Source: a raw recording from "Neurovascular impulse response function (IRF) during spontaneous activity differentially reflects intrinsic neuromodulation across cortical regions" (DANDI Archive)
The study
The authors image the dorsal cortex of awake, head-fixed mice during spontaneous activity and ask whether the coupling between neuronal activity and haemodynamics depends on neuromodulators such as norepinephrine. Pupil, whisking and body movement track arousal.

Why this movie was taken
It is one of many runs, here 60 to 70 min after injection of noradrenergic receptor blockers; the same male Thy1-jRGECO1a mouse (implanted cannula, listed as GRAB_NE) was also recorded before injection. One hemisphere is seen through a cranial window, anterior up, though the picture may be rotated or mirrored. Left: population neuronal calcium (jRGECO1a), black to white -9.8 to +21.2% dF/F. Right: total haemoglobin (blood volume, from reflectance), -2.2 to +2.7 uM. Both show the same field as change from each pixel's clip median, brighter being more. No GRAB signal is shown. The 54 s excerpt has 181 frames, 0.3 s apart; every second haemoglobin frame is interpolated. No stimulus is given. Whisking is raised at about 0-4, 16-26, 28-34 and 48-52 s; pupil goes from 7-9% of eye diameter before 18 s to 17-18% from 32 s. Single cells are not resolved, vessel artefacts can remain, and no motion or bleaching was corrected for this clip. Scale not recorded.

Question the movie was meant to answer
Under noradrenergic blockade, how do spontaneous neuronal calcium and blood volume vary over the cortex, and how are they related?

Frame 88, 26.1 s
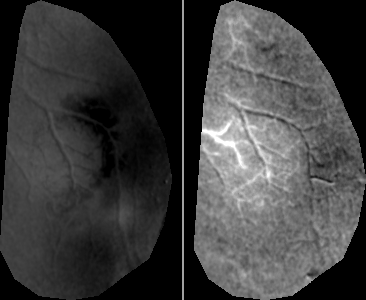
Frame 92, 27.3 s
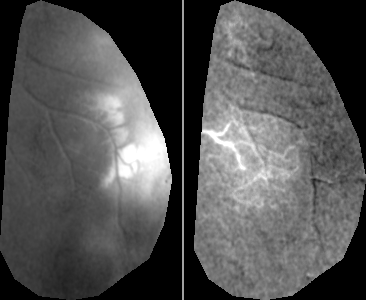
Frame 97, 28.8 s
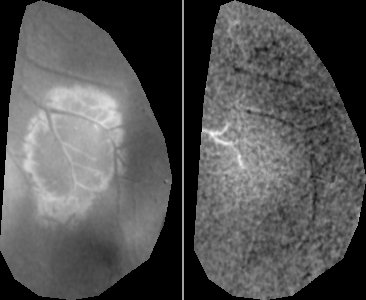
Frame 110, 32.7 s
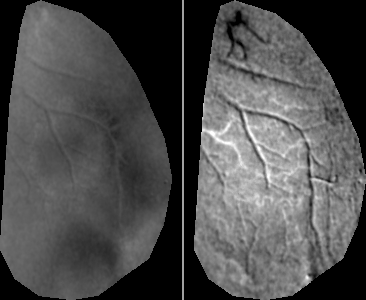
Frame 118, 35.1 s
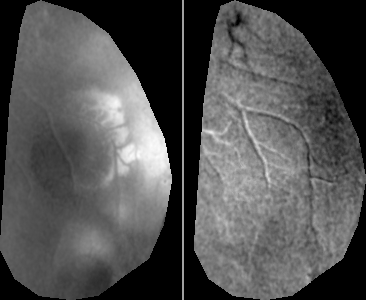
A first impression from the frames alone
One pial tree changes the sign of its response: filled after early whisking bouts, sharply emptied after late ones. Frames: this tree is modestly bright at about 3-9 s and 24-27.6 s, within or after the first two whisking bouts. It darkens strongly at about 31-35 s and 50-54 s, after the last two bouts, while nearby central and lateral vessels stay filled or fill. The emptying starts within a few seconds of whisking onset and stops at the edges of this one tree. The two dark episodes come as the pupil enlarges and after it has reached 17-18%; the filled episodes come earlier, when it was smaller. Known: arterioles can constrict to noradrenergic and other signals (NPY, serotonin, endothelin, myogenic tone). Inference: arousal state or a slow signal may set whether this territory dilates or constricts, despite receptor blockade. With only four bouts, the pupil link may be coincidence.

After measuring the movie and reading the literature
Frontal vessel tree empties after some whisking bouts
In one mouse given noradrenaline-receptor blockers, a vessel tree at the front of the cortex lost blood volume after 2 of 4 whisking bouts while nearby tissue did not, but neither a reversal of its response nor whisking as the trigger is established.

The tests that would carry the claim come first, and they are weak. Whisking does not predict this tree's blood volume over the clip (circular-shift p 0.22-0.44), and in the next run it does so at one of three lags (p 0.04). Vessel diameter and depth cannot be measured, and the pre-injection clip is a poor control. Trigger, constriction and drug effect are therefore untested inferences.

What is seen is solid. A branching vessel near the anterior midline empties twice, after 2 of 4 whisking bouts, reaching about -1.2 and -1.0 uM, while the medial and lateral arterial trees are above their medians. The fall is confined to the tree: shifted masks do not reproduce it, a mask drawn from one episode finds the other, and the calcium image shows the same tree with opposite sign, as expected when less blood absorbs light. Focus or motion is unlikely. Low blood volume alone is not special, since the medial tree falls to -1.4 uM around 41 s; the contrast with nearby tissue and the opposite phase are.

The early half of the claim does not hold. The 'filling' is a modest, mostly tonic brightness of 0.1-0.5 uM, present in quiet periods too, and subtraction of each pixel's clip median makes a vessel that later empties look bright earlier. Early changes, including a +0.4 uM rise around 23 s, lie within ordinary variation. The tree empties after some bouts and not others; a reversal is not shown.

In the following run of the same mouse it empties again after 2 of 4 whisking rises, less deeply, with the pupil at 4-11% of eye diameter. That speaks against a fixed pupil threshold; a graded link is open, because the deepest episodes had the largest pupils. It also sinks there once or twice without whisking. The pre-injection run shows no clear emptying, but near-continuous movement and a shifted window weaken that.

The simplest account, intermittent constriction with some arousal or movement events, has known ingredients. Blood volume in rostral frontal cortex falls slightly with locomotion although its neurons are more active (PMC6893036), and dural vessels mostly constrict while pial ones dilate (PMC4181491). Whether this tree is pial or dural is undecided. Chance vasomotion and waking from a sleep-like state (PMC7758068) remain rivals.

What is left as new is narrow: selective emptying of one frontal tree after noradrenergic blocker injection, in four episodes of one mouse, with blockade unverified. The source abstract ties arousal-related vasoconstriction to norepinephrine; its full text could not be found. The next step is a whisking-aligned average of this tree over all full-length runs before and after injection, with raw reflectance to settle vessel type.

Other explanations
1. Pial versus dural vessel. If pial, a single-tree view of the known frontal decrease; if dural (for example an anterior meningeal branch), the known locomotor dural constriction. For dural: tissue 6-20 px away does not fall similarly (-0.07 to +0.15 uM at 32-35 s, +0.37 to +0.50 uM at 50.7-54 s) while pial arteries fill. For pial: the branching resembles an anterior cerebral artery tree and continues past a surface vein. About 50:50, undecidable here.
2. Spontaneous vasomotion falling after whisking by chance: about 15%. For: no significant whisking relation in this clip, falls without whisking, other trees falling to -1.4 and -0.95 uM at other times. Against: depth relative to surroundings, and rec_16137860.
3. Awakening from a sleep-like dilated state: about 15% as main cause. Small pupils rise over the clip, and arterioles constrict on waking (PMC7758068); it could set the slow component. Against: neighbouring arteries fill at the same moments; sleep was not scored.
4. Response sign set by arousal or pupil (first reader): about 8%. Early changes lie within ordinary variation and emptying occurs at small pupil, but there are too few events to exclude a graded effect.
5. Motion, focus or wavelength-correction artefact: about 7%. Against: filled tree shape, seconds-long duration, recurrence, inverse copy in calcium. Motion does affect vein edges and probably the dips at 1.2 and 17.4 s.
6. Residual noradrenergic, NPY, serotonin or myogenic tone: cannot be separated.

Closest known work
Nearest: PMC6893036 (opened; Zhang et al. 2019): in awake mice, locomotion raises neural activity in rostral frontal cortex (2-4 mm rostral, 0.5-2.5 mm lateral) but reflectance rises there (small blood-volume decrease, n=11) while forelimb/hindlimb cortex fills. Same: frontal decrease with raised neural activity, opposite in sign to somatosensory cortex. Differs: regional average, locomotion, no noradrenergic blockade in the parts read, no single tree.
PMC4181491 (opened; Gao and Drew abstract): 29 of 40 dural vessels constricted with locomotion while all pial vessels dilated. Same: opposite signs in one field, and variability. Differs: somatosensory cortex, diameters measured.
PMC11931294 (opened at passages): early HbT decrease in a large draining vein at locomotion onset. Differs: vein, locomotion, whisker cortex.
PMC7758068 (opened at passages; Turner et al. 2020): arterioles dilate in sleep and constrict within seconds of waking. Differs: somatosensory cortex, not one tree among filling ones.
Left as new: only that one frontal tree can empty this selectively after receptor-blocker injection, in one mouse.

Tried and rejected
Sign reversal, by event-aligned changes: early rises within ordinary variation. Whisking as trigger, by circular shift: not significant here, weak in rec_16137860. Pupil threshold: not supported, graded link open. Uniqueness of depth: rejected, other trees fall as low in raw HbT. Mask circularity: tested with masks from single episodes. Motion and placement artefact: shifted masks and calcium channel.
Processing: subtraction of each pixel's clip median sets zero, so the early 'bright' state could be produced by the later emptying; it cannot produce the falls. The 54 s excerpt allows few bouts and may be unrepresentative of the run. Interpolating every second HbT frame blurs timing; black clipping understates depth; the displayed range is per movie but was converted to uM.
The calcium part of a check was spoiled by an integer overflow and is replaced by; calcium in a check used a mask about 4 px off and is not quoted. Template fits to rec_16137853 are unreliable. The bright early pattern is only weakly the negative of the dark one (r about -0.2).

